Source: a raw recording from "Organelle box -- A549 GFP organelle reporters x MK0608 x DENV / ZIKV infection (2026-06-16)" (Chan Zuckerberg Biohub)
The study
Live A549 human lung adenocarcinoma cells, each well with one GFP organelle marker and one mCherry virus reporter, are filmed with or without dengue or Zika virus, and with MK-0608 (a chemical inhibitor of viral genome replication) or its solvent DMSO.

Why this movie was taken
It is one of 9 fields listed for well A1, the uninfected, DMSO-only control, to compare with uninfected plus MK-0608 (30 uM) and dengue-infected wells with either treatment. Nobody chose it for what it shows. Top left: GFP-SEC61B, marking endoplasmic reticulum (maximum projection, perhaps not the cells' whole depth). Top right: label-free phase, one plane. Bottom left: mCherry reporter pAL40, a dengue infection sensor; from general knowledge, such sensors are anchored in the endoplasmic reticulum and move to the nucleus when cut by viral protease. Bottom right: merge, GFP green, mCherry magenta. Spinning-disk confocal, 0.353 µm per pixel; four frames, at 0, 6, 12 and 18 h after the first. Cells may move, divide or detach unseen between frames. Contrast is fixed, with gamma 0.7; the brightest parts can saturate. Bleaching, drift and focus are uncorrected. Fields of one well may overlap and are not independent replicates.

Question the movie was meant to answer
Without virus or antiviral, how do the cells, the endoplasmic reticulum marker and the sensor look, and does anything change over 18 h?

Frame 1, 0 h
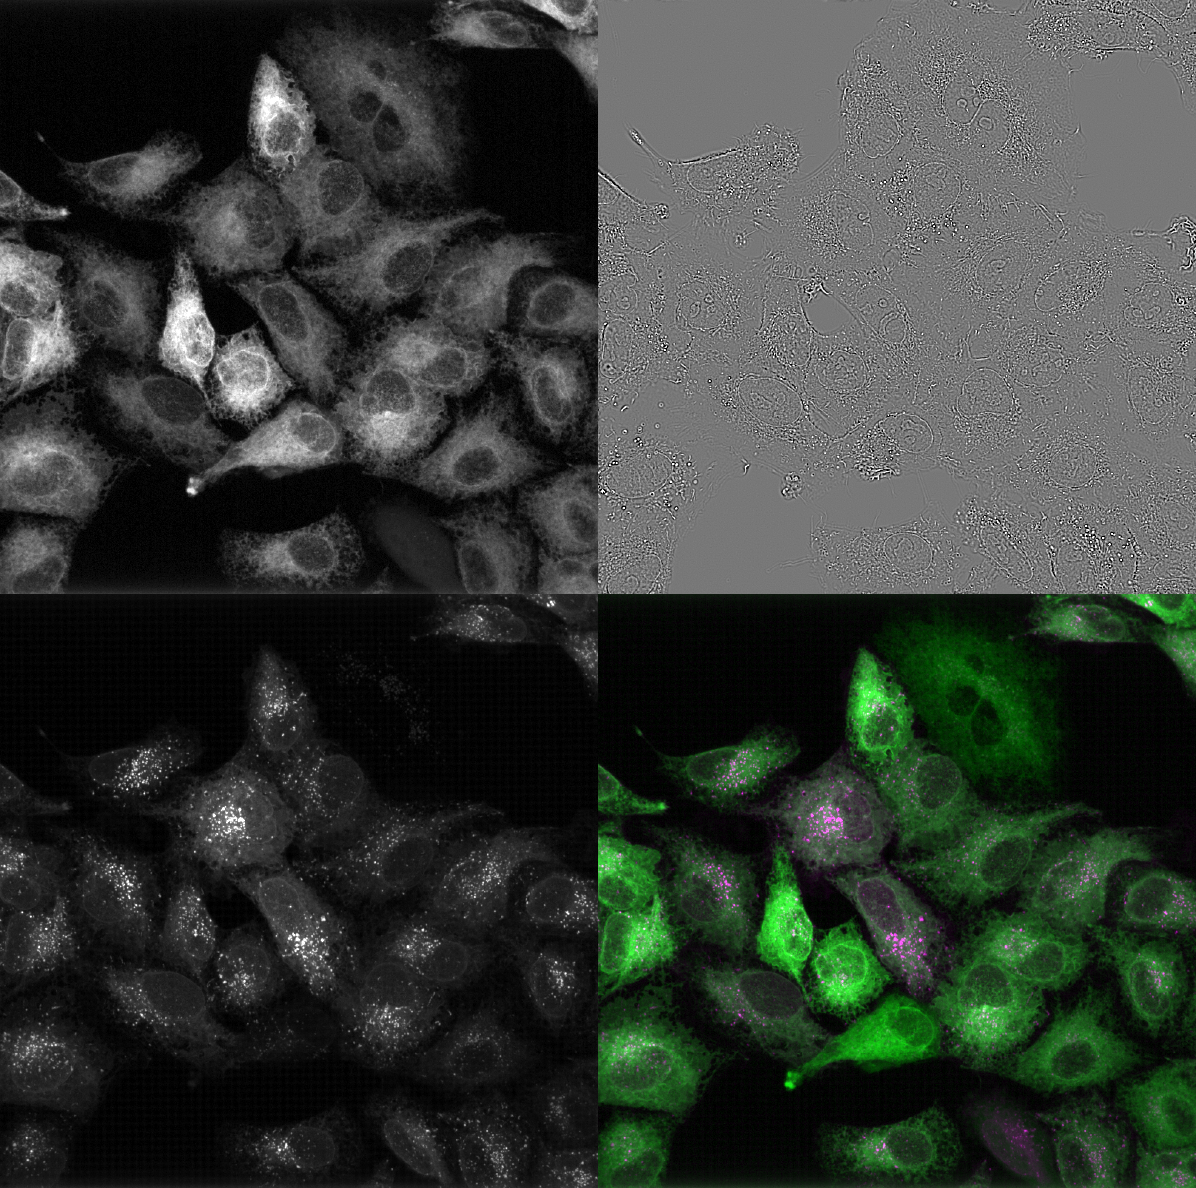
These A549 lung carcinoma cells carry two reporters of one membrane system. SEC61B is a subunit of the channel that passes new proteins into the endoplasmic reticulum (ER), so GFP-SEC61B traces the ER, which is continuous with the nuclear envelope. Dengue virus builds its replication sites on this membrane. The mCherry sensor is thought to be anchored there too, until viral protease releases a fragment that enters the nucleus, as in a published sensor of this kind [PMC9640912]. With no virus and only DMSO, this well tests how stable both reporters are on their own.

The cells look healthy at the start: most are spread and adherent, with about a third of the field still open and nucleoli visible in phase. GFP-SEC61B fills a lacy network that thins toward the cell edges and rims the nuclei. Its level varies widely between neighbours, and so does the sensor's, independently. One strongly GFP-positive tapered cell has almost no sensor. A cell near the lower edge has sensor but only a flat, weak GFP-channel glow with no network or rim, so it probably makes no GFP-SEC61B. A very large, dim cell has two nuclei, perhaps from failed cytokinesis.

The sensor forms a faint cytoplasmic haze, thin rims around nuclei and bright puncta clustered beside them. Even the cell lacking the GFP network has a sensor rim, so the rim is not GFP leaking between channels and supports ER anchoring. The puncta are probably lysosomes, where mCherry can be cut from its partner and keep fluorescing [PMC3931630], though aggregates are possible. No nucleus stands out as filled with sensor, as expected without viral protease.

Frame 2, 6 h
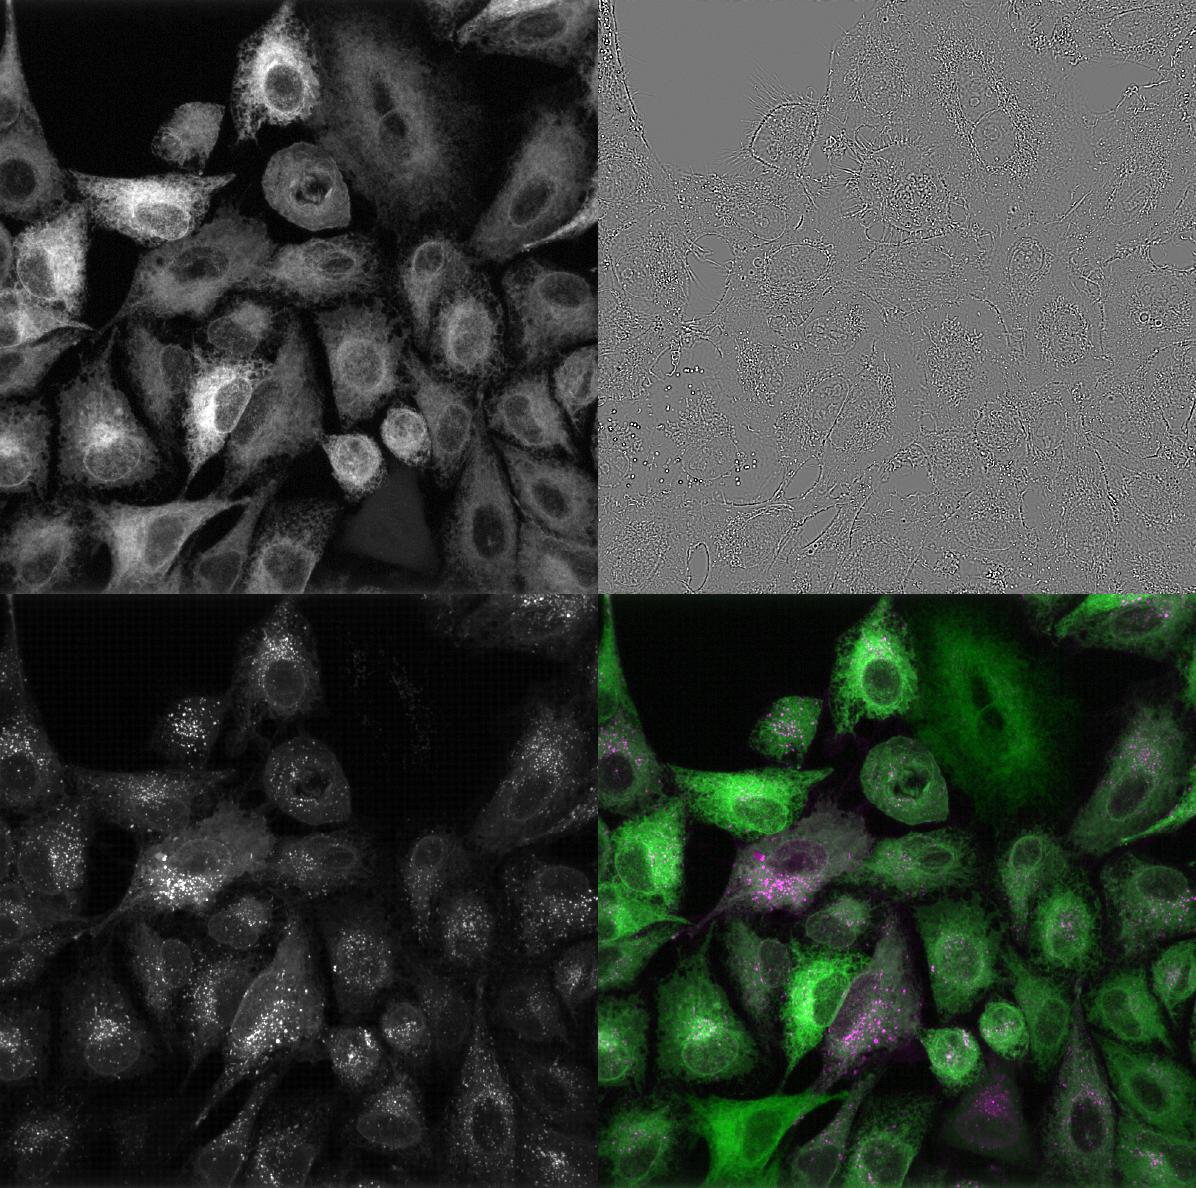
The uninfected cells are still migrating and dividing, so the ER is being reshaped by ordinary cell behaviour. Cells have changed shape and neighbours and have filled much of the space below the group; six-hour gaps leave most identities uncertain.

One smooth, compact cell is probably in mitosis: it has lost its nuclear rim, and GFP-SEC61B surrounds a dark centre crossed by bright streaks. In phase, fine fibres still tie its drawn-in edge to the substrate, as in cells rounding up to divide. In dividing cells generally, the nuclear envelope is absorbed into the ER [PMC3501164], which is largely kept out of the spindle and chromosome region. The sensor's haze avoids the same centre, so it follows the ER here too. Two small, rounded neighbours with matching reporter levels and nuclear rims are probably new daughters, though the division itself went unseen.

Two spread cells are far richer in sensor, relative to GFP, than the other cells with a clear GFP-SEC61B network, as two were at 0 h, so they are probably the same pair and not yet divided. In one of them the haze over the nucleus is about level with the nearby cytoplasm, but GFP-SEC61B is nearly as strong there too, so membrane above or below the nucleus probably explains it. Puncta remain beside nuclei, largest in the strongest expressors, and no nucleus is filled with sensor. The binucleate cell persists, as probably does the sensor-positive cell without a GFP network.

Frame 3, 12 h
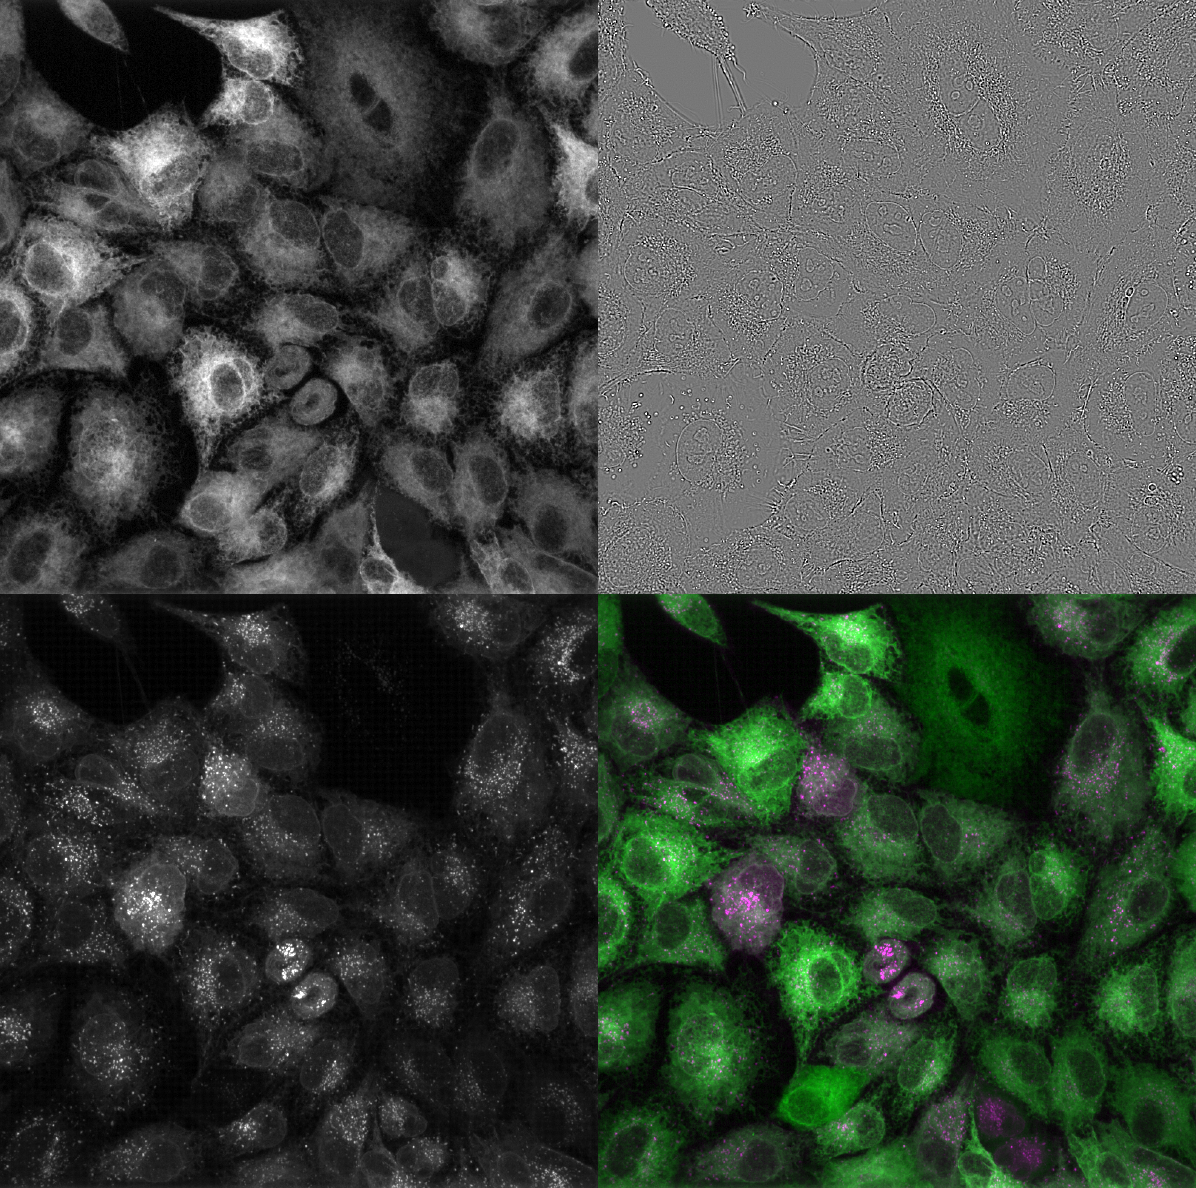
The uninfected population keeps dividing and crowding together, and division is passing both reporters on. In the middle of the group, two small, rounded cells face each other with dark, curved centres where GFP-SEC61B is excluded. They are probably sisters just finishing mitosis. Both carry large, bright sensor puncta and lie near where a sensor-rich cell was at 6 h, so that cell may be the mother and each daughter would have inherited a share of its puncta.

The other sensor-rich cell of 6 h has probably divided as well. Two smaller cells with its unusual excess of sensor over GFP now lie about 37 µm apart near its former place, both back in interphase with rimmed nuclei. The 6 h mitotic cell is gone; two neighbours with similar reporter levels near its place could be its daughters. The cell without a GFP network has become two bodies separated by a visible border, each with its own sensor cluster and rimmed nuclear outline, so it has probably divided too.

Open space has fallen to about an eighth of the field, while the binucleate cell remains dim and undivided. In the two interphase sensor-rich cells, haze over the nucleus is roughly half to nine-tenths of that in the cytoplasm, perhaps from membrane above and below it in the projection; no nucleus is filled with sensor. Crowding and inheritance, not protease cleavage, can account for the changes so far.

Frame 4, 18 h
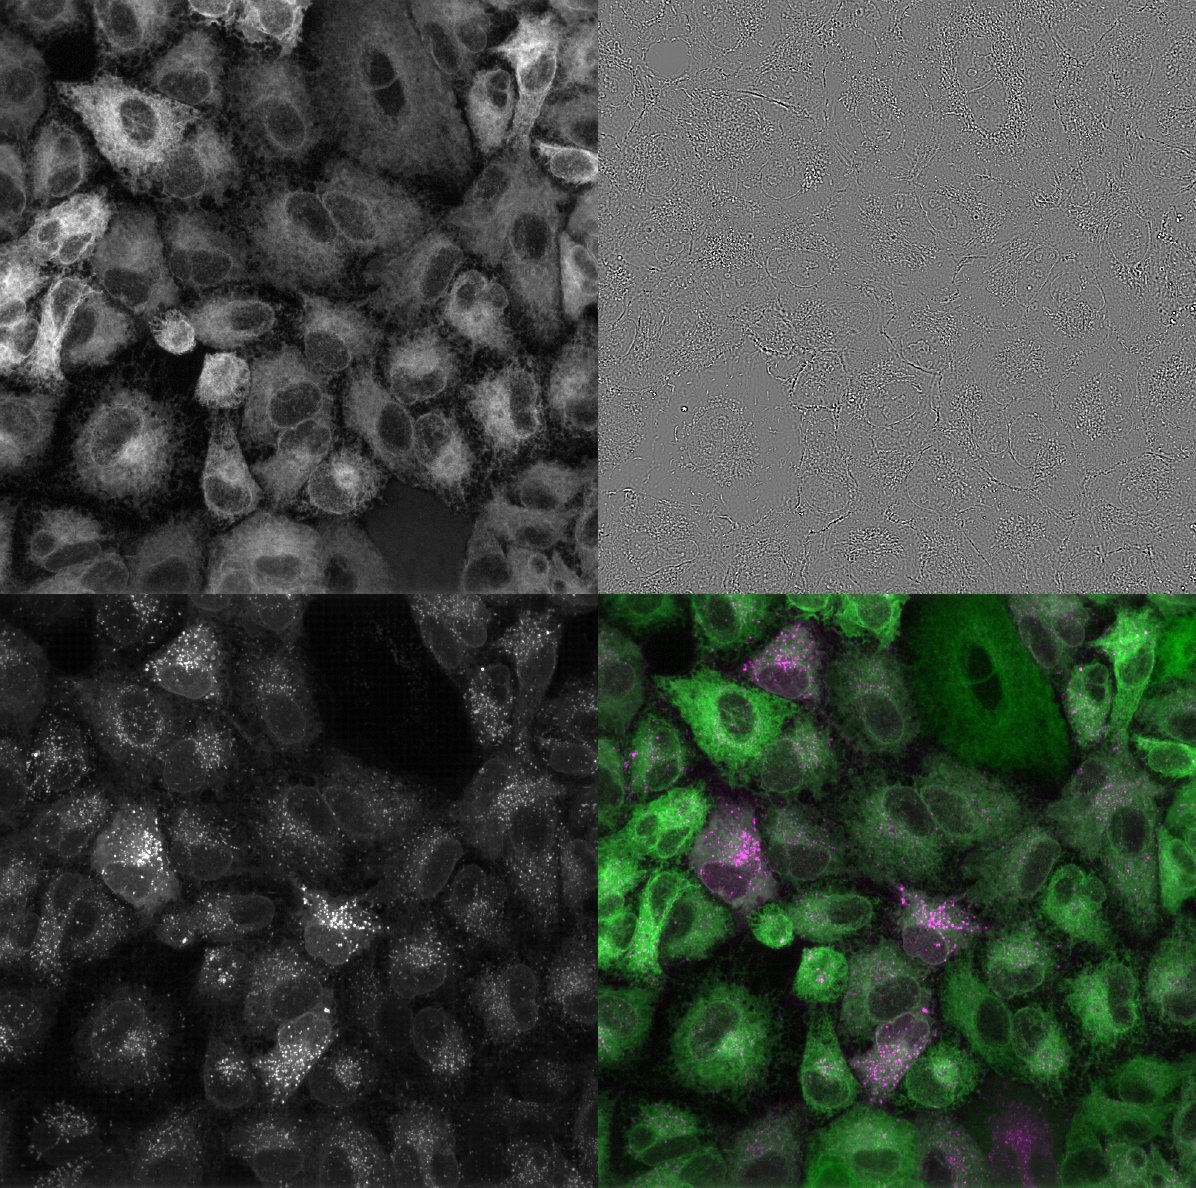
The two cells finishing mitosis at 12 h have probably returned to interphase. Near their former place are two spread cells rich in sensor puncta, their nuclei about 32 µm apart and each rimmed. If these are the sisters, both reporters have resumed their interphase pattern as the ER and nuclear envelope re-formed, and the puncta passed through division. The other sensor-rich pair also appears to remain, now further apart, so four such cells stand where there were two at the start.

Close by, two small, rounded, strongly GFP-positive cells lack clear nuclear outlines. They lie about where a spread cell with bright ER was at 12 h and may be its daughters, but their unequal sizes also allow rounding before detachment or death.

Neighbours have nearly closed the upper gap, leaving about 6% of the field open, and the binucleate cell remains undivided and almost sensor-free. The patch without a GFP network now holds one large sensor cluster between two rimmed nuclear outlines. It may be two daughters pressed together or one cell with two nuclei; no border is visible between them, so nuclear division is better supported than complete separation.

In the four sensor-richest cells, haze over the nucleus is still below that in most of the surrounding cytoplasm and no stronger than at 12 h. GFP-SEC61B is also present over these nuclei, which fits overlying membrane, though a small free pool of sensor cannot be excluded. Over 18 h, this uninfected field gives no sign of protease-driven nuclear entry; division and crowding dominate.

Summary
These uninfected A549 cells carry two ER-linked reporters that share a membrane system but report different things. GFP-SEC61B traces the ER and nuclear envelope. The sensor, probably ER-anchored, should send mCherry into the nucleus only when viral protease cuts it. At 0 h, spread cells showed a lacy ER, nuclei rimmed by both reporters, faint sensor haze and bright juxtanuclear sensor puncta. At 6 h, one compact cell had lost its nuclear rim and excluded both reporters from much of its centre, as expected in mitosis. At 12 h, two rounded, probable sisters still excluded GFP-SEC61B from curved, chromosome-like regions, and both held large puncta. By 18 h, two spread, puncta-rich cells near that place had rimmed nuclei, so they are probably the same pair after the nuclear envelope re-formed. A second sensor-rich cell probably also divided between 6 and 12 h, taking such cells from two to four. Migration and probable divisions cut open space from about 35% of the field to 6%. The ER was remodelled with cell shape and division, but its interphase organisation persisted.

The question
The movie answers this clearly for the visible pattern in this field, but only partly for the control condition. In all four frames, most cells look healthy, with a reticular ER and rimmed nuclei. The sensor stays as cytoplasmic haze, thin rims and puncta, and no nucleus is filled. Haze over the nuclei of the sensor-richest cells shows no steady rise from 0 to 18 h, and GFP-SEC61B is present over those nuclei too. What changes is crowding, cell shape and division (6, 12 and 18 h). In cell-covered areas the typical GFP level rises only about 5%, while the sensor's rises about 30%; smaller rises of about 20% in another uninfected DMSO field and an uninfected MK-0608 field suggest crowding or expression, not virus. Brief or rare nuclear signal could still be missed. This movie alone cannot show that the sensor works, but in one dengue-infected field of the same experiment most nuclei were filled by 12 to 18 h, so an equally strong response here would have been obvious.

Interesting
1. The sensor puncta have almost no matching GFP-SEC61B spots: the sensor roughly doubles locally, GFP rises by about 6%. They may be lysosomes, where acid dims GFP but mCherry survives [PMC3931630], or sensor aggregates. I favour lysosomes with moderate confidence. LysoTracker or LAMP1 staining, and neutralising lysosomes with bafilomycin, would help separate these.

2. The very large binucleate cell stays undivided at every time point, with dim ER signal and almost no sensor beyond faint specks. It may have left the cell cycle after failed cytokinesis, its size diluting its reporters. Its persistence is clear, but arrest is a guess. EdU labelling, p21 staining and longer filming would test this.

3. SEC61B and sensor levels vary independently between cells: one cell has sensor but no GFP network, and by 12 h its place holds two such bodies. Puncta-rich cells also seem to pass puncta to both daughters. Separate transgene integrations or silencing could set the levels, while inheritance could make neighbours alike. The variation is clear, but lineage is uncertain at six-hour gaps. Frames every 10 minutes with nuclear tracking, and comparing sorted clones, would test it. Sensor-poor cells might also be missed as infected, which staining for viral antigen in infected wells could check.

